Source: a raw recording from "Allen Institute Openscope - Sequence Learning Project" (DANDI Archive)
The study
Head-fixed mice passively watched three 2 s greyscale natural movie clips (A, B, C) while two-photon microscopy imaged four visual cortical areas at two depths each. Random-order sessions came before and after training on the fixed sequence A-B-C, to ask whether cortical neurons come to predict a learned sequence.

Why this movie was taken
It is one of many recordings, not chosen for its content; it is a random-order session with no earlier training on record. Awake male mouse 683238, 99 days old (Cux2-CreERT2;Camk2a-tTA;Ai93), expresses GCaMP6f in upper-layer excitatory neurons; it brightens when a cell fires. Area LM, 165 µm deep, 23 min into the session. Left: fluorescence. Right: same field as dF/F against each pixel's median in this clip, 0 to +48%; flickering speckle is noise. Pixels 1.21 µm; 142 frames over 59.32 s, about 0.42 s apart, each averaging 4 raw frames, smoothed. Motion-corrected by the authors; bleaching uncorrected. Running speed 0 throughout. Onsets (s), back to back: A 6.8, 18.8, 38.8, 44.8, 48.8, 56.8; B 16.8, 20.8, 24.8, 30.8, 32.8, 46.8, 50.8; C 2.8, 4.8, 10.8, 14.8, 22.8, 36.8, 42.8, 58.8; grey screen otherwise.

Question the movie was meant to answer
Which cells, if any, change in brightness, when, and does this relate to the clips or grey screen?

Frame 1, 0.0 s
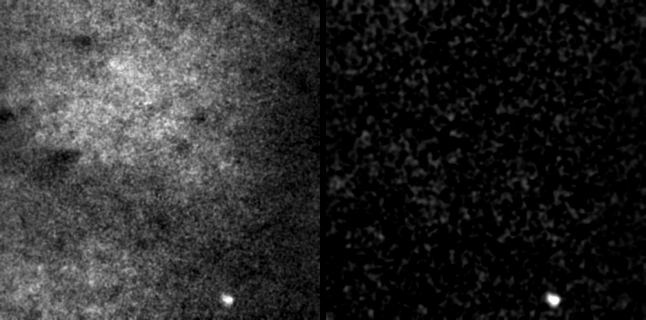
This is upper-layer cortex in LM, a higher visual area that receives input from V1 and other visual areas. The labelled cells are excitatory pyramidal neurons expressing GCaMP6f. When such a cell fires, calcium enters through voltage-gated channels and binds the sensor, which brightens within tens to hundreds of milliseconds and fades more slowly, so each 0.42 s frame reports recent spiking rather than single spikes. The diffuse glow is probably neuropil, the mesh of labelled dendrites and axons plus out-of-focus cells, and the dark gaps are probably blood vessels, which lack sensor and absorb light. The experiment will show three clips in random order to a mouse with no recorded training, giving a baseline for which cells respond before any sequence could be learned.

The mouse is still and viewing grey, 2.8 s before the first clip. The population is mostly quiet: one compact, soma-sized source near the field's edge stands far above its own clip median, so it is probably a neuron in the middle of a calcium transient rather than a constantly bright cell. No listed clip precedes it, so this firing is likely spontaneous or internally driven. The close-up area holds only noise-like speckle, with no distinct active soma.

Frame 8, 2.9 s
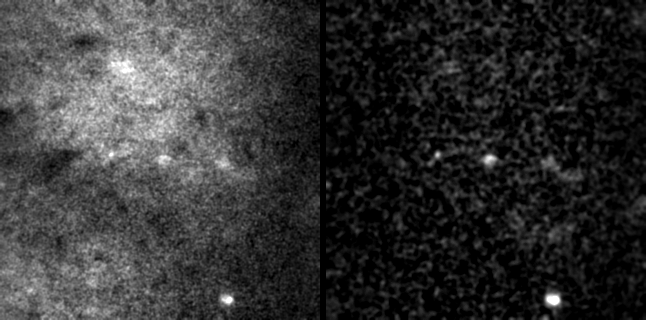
Before any clip appears, LM is already active in a sparse, shifting way: individual pyramidal cells fire briefly against grey, so this activity is probably spontaneous or internally driven. One neuron in the brighter neuropil lights up sharply by 0.8 s, is weaker at 1.7 s and has almost returned to baseline by 2.1 s, as expected for a short burst followed by calcium clearance. Around 2.1 s, three nearby sources brighten together with a faint haze, then mostly fade within a frame. They may share input, but one coincidence cannot show that.

The edge neuron stays bright throughout. GCaMP6f decays within a few hundred milliseconds of a small burst, so this cell is probably firing repeatedly, a longer episode than the single transient I suggested earlier.

Clip C begins at 2.8 s. At 2.9 s a new soma-sized source and a smaller spot appear, with a slight field-wide rise, but this 0.42 s average sits too close to onset to call them visual responses.

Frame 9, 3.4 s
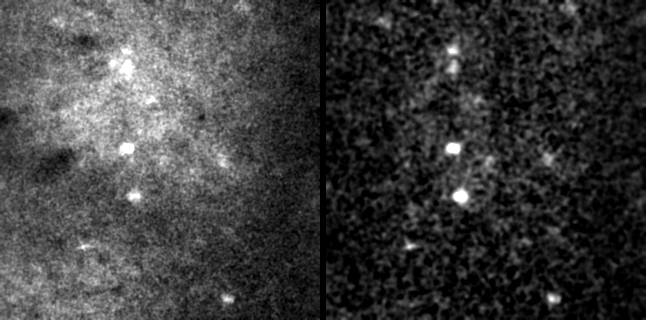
About 0.6 s into clip C, a new, sparse set of LM neurons is firing, and this is the first activity with timing that suits a visual response. Two soma-sized sources that were at baseline at 2.9 s now reach the top of the dF/F scale, so each probably fired a burst of several spikes within the last half second. Two neighbouring sources in the brighter neuropil rise more weakly, and a thin spot elsewhere could be a dendrite or the edge of a soma. Most of the field stays quiet, as expected if each neuron prefers particular features of the clip. Similar bursts occurred on grey, though, so later C onsets must show whether these cells follow the clip.

The soma that appeared at 2.9 s has already faded to a faint trace, so its burst was brief. The edge neuron has dimmed clearly for the first time, so its long firing episode is probably slowing as calcium is cleared.

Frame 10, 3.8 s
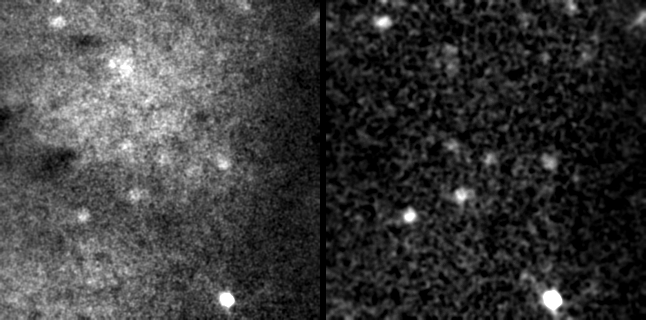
About 1 s into clip C, the active set in LM has turned over again: most neurons that fired at 3.4 s are falling silent while others start. Of the two strongest bursters, one is nearly back to baseline and the other is dimmer but still clear. Both have probably stopped or slowed, with the second clearing a larger calcium load or still firing a few spikes. The two neighbours in the brighter neuropil have also faded.

Meanwhile, one soma has risen from baseline, and another far from it has brightened from a faint trace. Different moments of the clip could be driving different cells, but similar turnover occurred on grey, so a single presentation cannot separate the two. The thin spot has vanished; the new soma lies clearly apart from it, so it was not that cell's edge.

The edge neuron has rebounded strongly, so its dimming was a brief lull, not the end of its firing episode as I suggested. It was active before the clip, so this renewed burst need not be visual.

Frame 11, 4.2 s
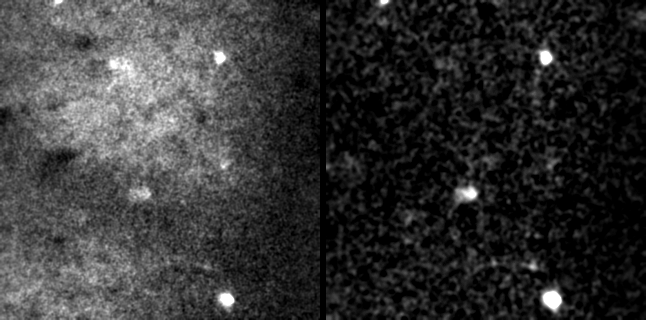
About 1.4 s into clip C, LM's active set has turned over again. A soma-sized neuron far from the other active cells goes from near baseline to the top of the dF/F scale within one frame, probably from a burst of several spikes. Meanwhile, two of the clearest cells at 3.8 s fall almost to baseline, so their bursts have ended and calcium is clearing.

One source seems to shift sideways by about a soma's width, but neurons do not move this fast. More likely, its faint neighbour at 3.8 s is now the stronger of two adjacent cells while the first fades. A thin extension beside the pair may be an active dendrite.

Near the edge neuron, which stays very bright, a beaded thread rises faintly, probably a dendrite or axon; its parent cell is unclear. A source cut off by the opposite border also brightens. Whether this succession follows the clip needs C's repeats.

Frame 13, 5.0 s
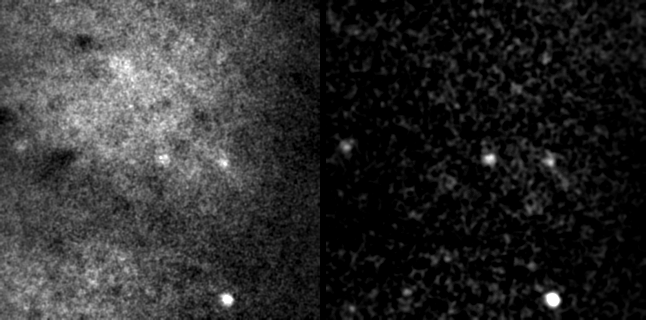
LM's active set turns over again as clip C ends and immediately repeats at 4.8 s, giving the first direct test of whether these cells follow the clip. The neuron that burst at 4.2 s fades through 4.6 s to a trace, as expected if spiking stopped and calcium is being cleared. The adjacent pair also falls to baseline, and the source cut off by the border is gone by 4.6 s. The beaded thread shrinks to one spot, then nearly vanishes, so its calcium rise was brief.

A soma near the opposite side from the edge neuron lights up by 4.6 s, before the repeat, and is already weakening. By 5.0 s two other neurons have risen, one from a faint trace and one from baseline. The second is probably the soma that appeared at 2.9 s, at the same early phase of the first C. That could be a response to C's onset, but this cell was also active 1 s into the first C, so it may simply be in an active spell.

The edge neuron stays bright across the boundary, so its activity still shows no clear link to the clip.

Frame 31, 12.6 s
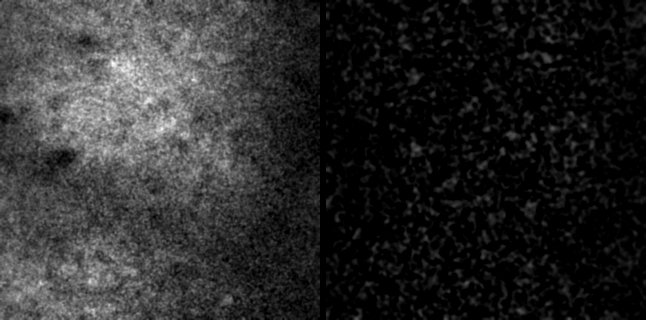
LM's firing thins out and the edge neuron's long episode ends, while two other neurons begin to repeat late in C. The neuron that burst 1.4 s into the first C fires again at 6.3 s, 1.5 s into the second, together with one of the adjacent pair. At 12.2 s, 1.4 s into the third C, the first bursts again and the pair shows only a trace. A late feature of C may drive them.

The edge neuron dims through the second C and nears baseline by 7.6 s, as expected if repeated spiking slowed and calcium was cleared. It stays quiet when C returns, so C probably was not what sustained it.

The first A also recruits cells in order. A soma near the border opposite the edge neuron flashes at 7.2 s, 0.4 s in. At 8.0 s, 1.2 s in, a neuron near the lower corner, one in the brighter neuropil and a few others fire together. All are near baseline on grey by 8.8 s. No soma is active at 10.1 s, and the field-wide signal is lower, perhaps reflecting less neuropil input, though haemodynamics could contribute.

At 11.4 s, 0.6 s into the third C, one soma bursts, but the two that burst at this phase of the first C stay silent, so early-C firing looks less reliable.

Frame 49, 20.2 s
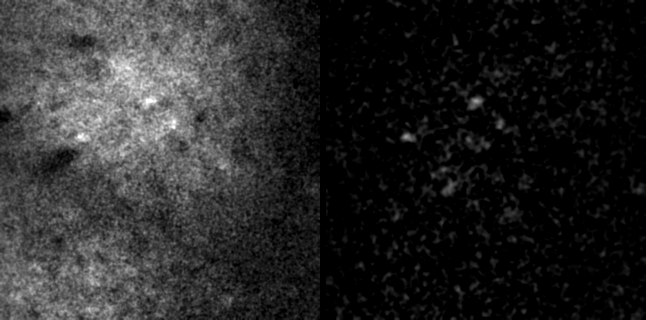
LM stays sparse and most bursts last only one to three frames, but some firing returns with its clip. On grey at 13.9 s no soma inside the field is clearly active, only faint patches at the borders. At 16.4 s, 1.6 s into the fourth C, two widely separated somas reach or approach the top of the dF/F scale. One is the member of the adjacent pair that fired late in the first two Cs; the other lies beside the dark vessel gap and began firing at 16.0 s. The other late-C neuron rises too, but weakly.

By 17.7 s, 0.9 s into the first B, both strong somas are silent and three others are active. At 18.1 s, 1.3 s into B, a neuron cut off by the border bursts to the top of the scale and is dimming by 18.5 s.

A begins at 18.8 s. One of the faint sources at 18.9 s is the soma that flashed early in the first A. At 19.8 s, 1.0 s in, the brighter-neuropil neuron from the first A fires weakly and the lower-corner neuron shows at most a trace. At 20.2 s three or so neurons fire moderately, so the set recurs at reduced strength. Background is also low late in A, so a low diffuse signal is not unique to grey.

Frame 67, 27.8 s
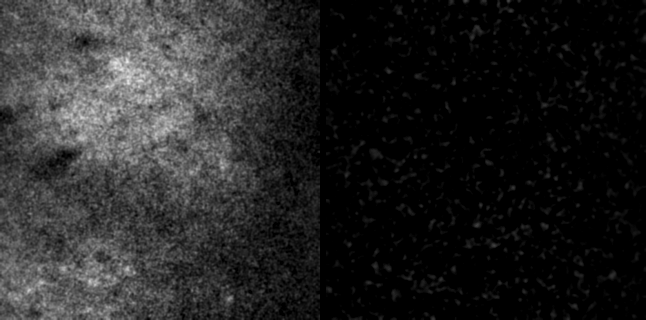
One neuron now follows clip B for three presentations running. Cut off by the border, it burst 1.3 s into the first B, is silent at 21.5 s, rises by 21.9 s, 1.1 s into the second B, and stays near the top of the dF/F scale through 22.7 s. It is back at baseline by 24.0 s in C, then rises again at 26.1 s, 1.3 s into the third B, and is dark on grey by 27.8 s. The field shifts by less than half a micrometre, so tissue movement at the border does not explain the signal. A feature in the second half of B probably drives it, with spiking that outlasts a single frame; the B repeats from 30.8 s will test this.

Late-C firing persists only in part: one of the adjacent pair rises weakly 1.6 s into the fifth C, while the other late-C neuron stays silent.

The rest of LM looks less reliable. The cells active at 20.2 s are silent by 21.5 s. One soma in the brighter neuropil fires in B at 21.9 s and again early in C at 23.1 to 23.6 s, so it is not tied to either clip. Two others fire at 22.7 s and do not repeat at 26.5 s.

On grey at 27.8 s no soma is clearly active. Background was already low during B at 26.5 s, so grey alone does not explain it.

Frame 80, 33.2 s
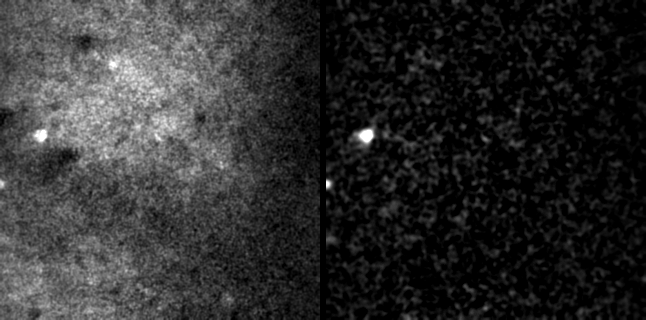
The border neuron passes its promised test and fires in the second half of B for the fourth time in four. After quiet grey it reaches the top of the dF/F scale at 32.0 s, 1.2 s into the fourth B, holds at 32.4 s, and is nearly dark by 33.2 s, so it fires a short, well-timed burst. At 33.2 s, 0.4 s into the fifth B, a different border source and the soma beside the vessel burst. Neither was active at this phase of the fourth B, and the vessel soma also fired late in the fourth C, so neither follows B.

One of the late-C neurons fires strongly at 31.1 s, 0.3 s into B, so C is not the only thing that drives it.

Grey is not silent. At 30.3 s, before B, a soma in the brighter neuropil fires strongly and fades over about a second. It is probably the neuron that burst on grey at 0.8 s, so it may be prone to spontaneous firing. The edge neuron glows weakly, its first sign of activity since its long episode. Two thin, diverging processes light up near the border neuron's position; they are probably dendrites of a cell outside the field, since they stay dark when the border neuron bursts.

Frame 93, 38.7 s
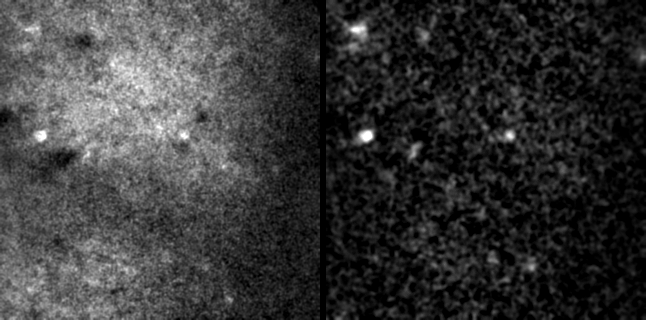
The border neuron fires in a fifth consecutive B, and LM then empties on grey before firing again in C. The border neuron is faint at 33.7 s, peaks at 34.1 s, 1.3 s into the fifth B, and dims at 34.5 s, within its usual window; the border source of 33.2 s was a different one. A soma near it bursts even more strongly from 33.7 s and fades more slowly. That soma was quiet in the first four Bs, so it does not share the neuron's reliability.

The soma beside the vessel falls close to baseline by 34.1 s. It fires again 0.6 s into C at 37.4 s and builds to the top of the dF/F scale by 38.7 s, so its spiking probably intensified. It has now been active in both B and C; shared features could drive it, but so could internal fluctuations.

By 36.2 s on grey, no soma is clearly active. C begins at 36.8 s; one soma is active at 37.0 s, and a thin process, probably a dendrite, lights up briefly at 37.9 s. At 38.3 s, 1.5 s into C, both late-C neurons rise weakly, again at their usual phase. Several sources and the diffuse signal rise at 38.7 s, just before A.

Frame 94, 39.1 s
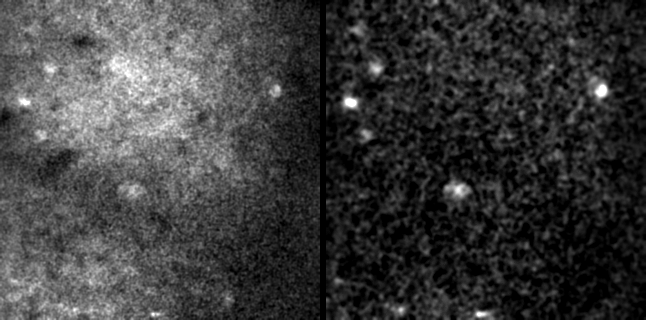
LM swaps much of its active set within one frame as C gives way to A at 38.8 s. The soma beside the vessel, which peaked at the end of C, falls from the top of the dF/F scale to a faint trace, so its spiking has probably slowed and calcium is clearing. The other late-C sources fade almost to baseline.

Two widely separated somas, both near baseline at 38.7 s, now reach the top of the scale, probably after several spikes each, and a third rises moderately. One of the two has done this before: it flashed 0.4 s into the first A and faintly just after the second began, and it has been quiet at other times. This strong burst makes three early-A responses in three, so the onset of A probably drives it, with variable strength. Its companion was silent early in the first A and only faint in the second, so it is less secure.

A broader source, wider than one soma, also brightens: probably adjacent cells, or a cell with its proximal dendrites. A source cut off by the lower border lights up too, far from the late-B neuron. At 0.3 s into A, this is late enough for an onset response, since visual input usually reaches mouse cortex within about 0.1 s.

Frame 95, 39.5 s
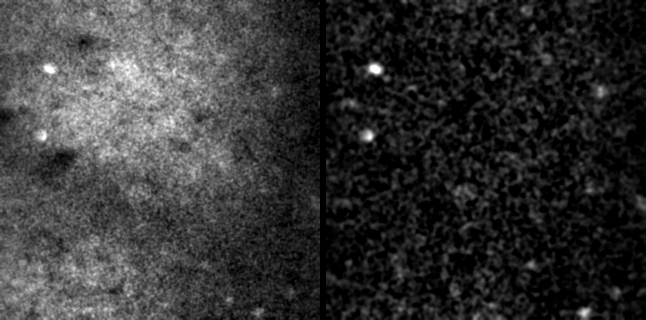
About 0.7 s into A, LM's active set partly hands over: the strongest early bursters stop while two weaker cells intensify. Of the two somas at the top of the dF/F scale at 39.1 s, one is almost at baseline and the other keeps a faint trace, so both bursts were brief and calcium is clearing. The broader source fades to a faint patch, and the source on the lower border is gone.

Meanwhile, the soma that was rising moderately reaches the top of the scale, so its spiking probably built up across two frames. It did not fire at this phase of the two earlier As, so a link to the clip is unsupported. The other cell that strengthens is the soma beside the vessel. It had peaked at the end of C and was fading at 39.1 s, so this is a second burst after a brief lull, not a new response building up within A. Its activity crosses the clip boundary, which suggests internal drive or features shared by the two clips. A different source, near the lower border, also appears, and the lower-corner neuron begins to brighten.

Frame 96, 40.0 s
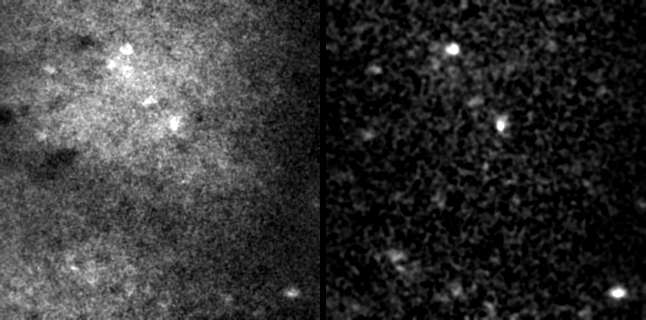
About 1.2 s into A, LM passes its firing to a third set of neurons, part of which has answered this clip before. The two cells that were strong at 39.5 s have dropped to faint traces within one frame, so their spiking has probably slowed and GCaMP6f is reporting calcium being cleared. The source by the lower border has gone dark too.

Three widely separated somas now reach the top of the dF/F scale. The one near the lower corner, which was a trace at 39.5 s, and the one deeper in the brighter neuropil fired together 1.2 s into the first A. In the second A the neuropil cell fired weakly and the lower-corner cell at most faintly. Their joint return suggests that a feature about 1 s into A drives both, with strength that varies between presentations. The third, near the edge of the brighter neuropil, fired early in the first C but not in the earlier As, so this burst need not belong to the clip. Among the weaker patches, one was also active at 8.0 s with the first set and may be another member of the A group.

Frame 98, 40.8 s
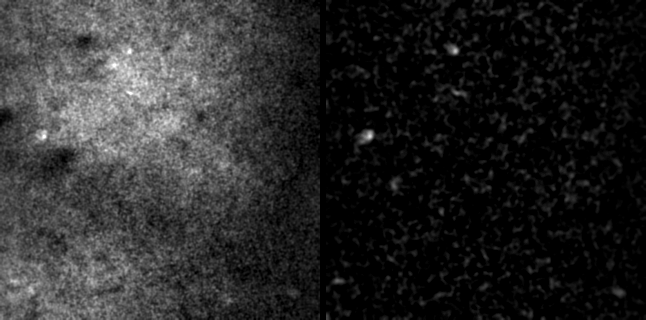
LM's firing winds down in the last part of A, before the screen turns grey at 40.8 s. The three strong neurons do not stop together. The one deeper in the brighter neuropil is almost at baseline by 40.4 s, so its burst was brief. The cell near the lower corner dims in two steps to a trace. The third stays at the top of the dF/F scale through 40.4 s and only then falls, so it probably kept spiking longer.

The soma beside the dark vessel gap brightens again, moderately, at 40.4 s, 1.6 s into A, and holds at 40.8 s. This is the cell that peaked late in C and burst again at 39.5 s, so it has fired in waves since early in C, for over 3 s, without settling on one clip. It is better read as a neuron in an active spell than as a late step in a response to A.

The diffuse signal also drops from 40.4 s, while A is still playing, so grey did not start the decline. It was also weaker by the end of the first A. Reduced neuropil input could contribute, as could haemodynamics.

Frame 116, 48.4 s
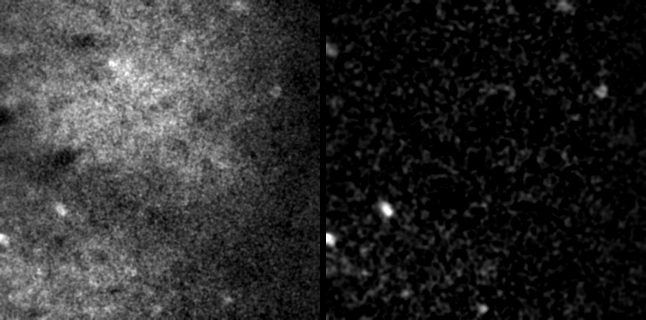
LM repeats its responses to A and B, while C draws only weak ones. The population is silent on grey at 42.1 s. At 44.2 s, 1.4 s into C, the two late-C neurons and the soma beside the vessel rise faintly, so the vessel soma's strong burst does not recur and the late-C cells keep their phase at low strength.

In A, the early soma fires weakly at 45.0 s, 0.2 s in, and its companion barely rises. At 45.9 s, 1.1 s in, the lower-corner neuron fires strongly and its partner in the brighter neuropil more weakly. Firing at this phase has now been seen in four of four As for the neuropil cell, and clearly in three for the lower-corner cell. The cell that peaked at 39.5 s and the longer-firing cell of that A stay dark, so those bursts were not reliable steps of a response.

By 47.1 s, just after B begins, all are near baseline. At 48.0 s, 1.2 s into B, the border neuron rises and at 48.4 s it reaches the top of the dF/F scale, its sixth match in six. The nearby soma that burst in the fifth B fires strongly too, somewhat later in the clip than before, so it follows B loosely at best.

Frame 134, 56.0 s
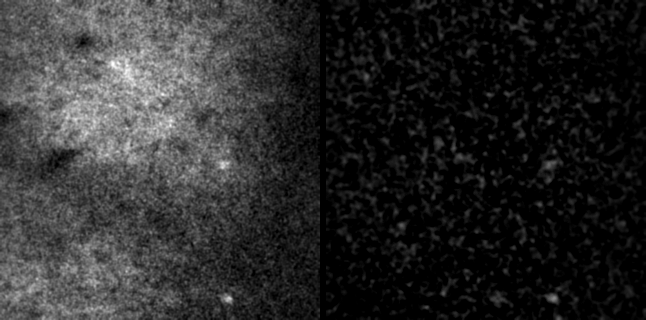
LM answers A weakly but in order and B strongly, and the edge neuron then fires again on grey. At 49.2 s, 0.4 s into A, both early somas rise moderately; they are silent by 49.6 s. At 50.1 s, 1.3 s in, the lower-corner neuron fires clearly and its neuropil partner weakly. The proposed A series thus recurs in its early and 1.2 s members. At 50.9 s the soma beside the vessel fires afresh, 0.1 s into B, having been dark at 50.5 s, so this is not lingering calcium from A.

At 52.2 s, 1.4 s into B, the border neuron again reaches the top of the dF/F scale and holds at 52.6 s, its seventh match in seven. Its strong 48.4 s companion stays near baseline while two other cells burst, so the reliable drive is not shared by all neurons active late in B.

On grey the field falls quiet. From 54.3 s a soma beyond the brighter neuropil fires, and at 54.7 s the edge neuron returns to the top of the scale, then fades over about a second to a trace by 56.0 s. This is one strong burst rather than another long episode, again without a clip, so this cell is probably driven internally. A third soma bursts briefly at 55.1 s.

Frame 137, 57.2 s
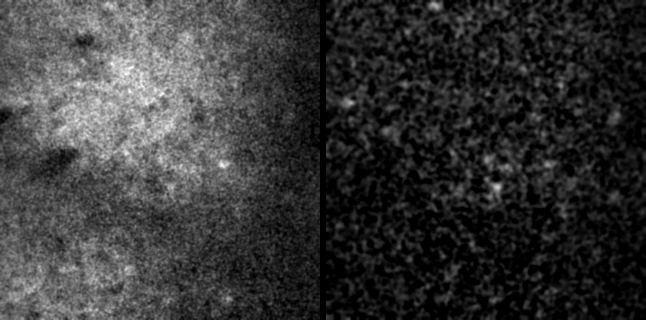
One LM neuron fires a second strong burst on grey before clip A, so A cannot have triggered it. This soma, the one that began firing at 54.3 s, rises from a faint trace at 56.0 s to the top of the dF/F scale by 56.4 s. Its spiking had therefore only paused. It is dimmer at 56.8 s and leaves only a trace at 57.2 s, as expected when firing slows or stops and calcium is cleared. The edge neuron, which burst alongside it at 54.7 s, has faded without a second burst, so the two need not share a drive.

A begins at 56.8 s. By 57.2 s, 0.4 s in, a few scattered sources rise weakly. One is the early-A soma, which has now brightened within the first half second of all six As, though only weakly here. The companion that burst with it at 39.1 s stays near baseline, so it is a less faithful follower. The diffuse signal creeps up, starting on grey, so rising neuropil activity or haemodynamics are as plausible as visual drive.

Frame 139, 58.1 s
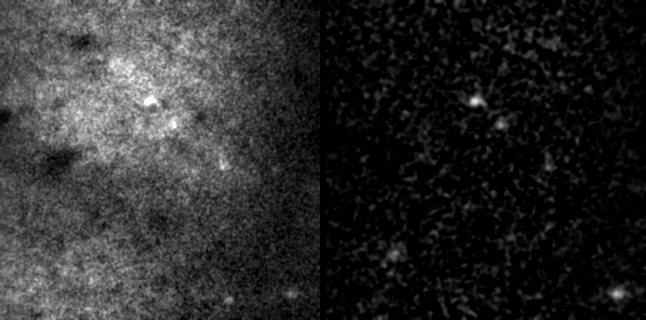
LM's A group fires again, as a neuron near the lower corner bursts 1.3 s into the clip after baseline at 0.8 s. It has fired at 1.1 to 1.3 s in five of six As and at most faintly in the second, and has been near baseline outside A apart from fading calcium as A ended, so a feature about 1 s into A very probably drives it. Its partner in the brighter neuropil is moderately active too, as at this phase of every A. A weak source elsewhere also belongs to this group, having risen with the lower-corner cell in most As. These cells probably receive related visual input.

The strongest neuropil source at this moment is a neighbour that forms an arc around a dark centre, which would fit sensor excluded from the nucleus. It also fired late in three earlier As but not in all, and once on grey, so it follows A less faithfully.

At 57.6 s, a soma on the other side of the vessel region rises moderately with a smaller spot, and both are near baseline by 58.1 s. It is not the soma that fired in waves at 38 to 41 s, which stays silent here. Diffuse signal falls while A still plays, as in most earlier As.

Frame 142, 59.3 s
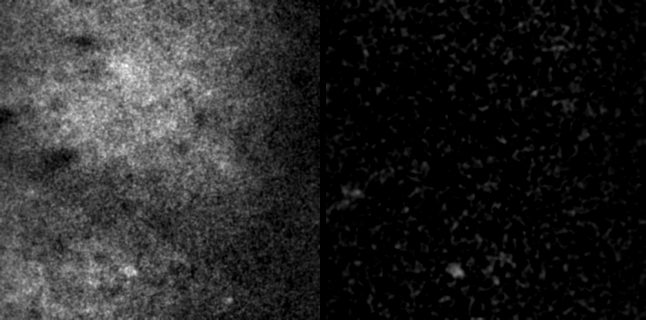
LM falls almost silent before A ends, then a different, weaker set of neurons appears as C begins. By 58.5 s, 1.7 s into A, the strong neuropil soma and its neighbour are near baseline and the lower-corner neuron leaves only a trace. Their bursts were therefore brief, and calcium is clearing.

C starts at 58.8 s. Two small neighbouring spots at 58.9 s are too close to onset to assign to it, and they are gone by the next frame. At 59.3 s, 0.5 s into C, one soma fires moderately and a weak, patchy source rises near the border, possibly dendrites or a dim cell. Neither approaches the strong bursts 0.6 s into the first and third C. The late-C neurons cannot be tested, because the record ends before their phase.

Across the clip, much of the firing is sparse and variable on clips and grey alike, but a reliable minority stands out. The border neuron fired in the second half of all seven Bs. A small group fired at fixed times in A: one soma just after onset in all six, and the lower-corner cell and its partner about 1.2 s in. Two cells fired weakly but repeatedly late in C.

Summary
Upper-layer pyramidal neurons in LM fire in short bursts. Each burst admits calcium, which GCaMP6f reports within tens to hundreds of milliseconds and which then clears, so somas brighten and usually fade within one to three frames. Firing here was sparse, and the active set turned over about every half second. One edge neuron was an exception: it stayed bright from the start, with a brief lull at 3.4 s, neared baseline only by 7.6 s, and burst once more on grey at 54.7 s. Grey was often quiet (10.1, 27.8, 36.2, 42.1 s), yet strong bursts also occurred there (0.8, 30.3, 54.7, 56.4 s). Within this variable background, a few cells fired at the same moment of a clip each time it returned. A border-cut neuron burst in the second half of every B. A small group fired in order through A, one soma just after onset and others about 1.2 s in. Two neurons tended to fire about 1.5 s into C. The movie ended nearly silent, early in C.

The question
Largely answered for this minute: many cells changed brightness, mostly for about a second or less, and a minority followed the clips. The border neuron fired 1.1–1.9 s into all seven Bs and never independently of B. One soma brightened within 0.5 s of all six A onsets. The lower-corner neuron fired 1.1–1.3 s into five of six As and at most faintly in the second; a neuropil partner fired then in all six. Shuffling the clip labels over the whole field did not produce matches this strong. Two late-C neurons are weaker cases: one fired in five of seven complete Cs with traces in the others, the other in six of seven but also once in B. Other strong bursters, including the soma beside the vessel, fired across clips, and no cell was found to follow grey. In a recording of apparently the same field four days later, after three training sessions, the cells at the matching positions kept their preferences: the border neuron fired only in B, in seven of eleven complete presentations, and the lower-corner neuron only in A, in six of eight. One minute cannot test sequence learning.

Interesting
The edge neuron fired for over 6 s across grey and C, then again briefly on grey, and ignored later clips. In the later recording, the cell at its position again had two bouts of over a second, one in C and one mainly on grey. Internal drive or unusual excitability would fit, and I am confident that it is not clip-locked, but not of the cause. Targeted recording could measure its spiking.

The soma beside the vessel fired in waves from 37.4 to 40.8 s, across C and A, and in short bursts in other C and B presentations. It may respond to features common to the clips or follow internal fluctuations. Registered cell masks and trial-averaged responses over the whole session would test this.

The diffuse signal was on average lower on grey than early in A and C, and fell through A in five of six presentations. It could reflect neuropil input that follows the clip, haemodynamics or both. My confidence in the pattern is moderate, and in its cause low. An activity-independent fluorophore would help separate these.

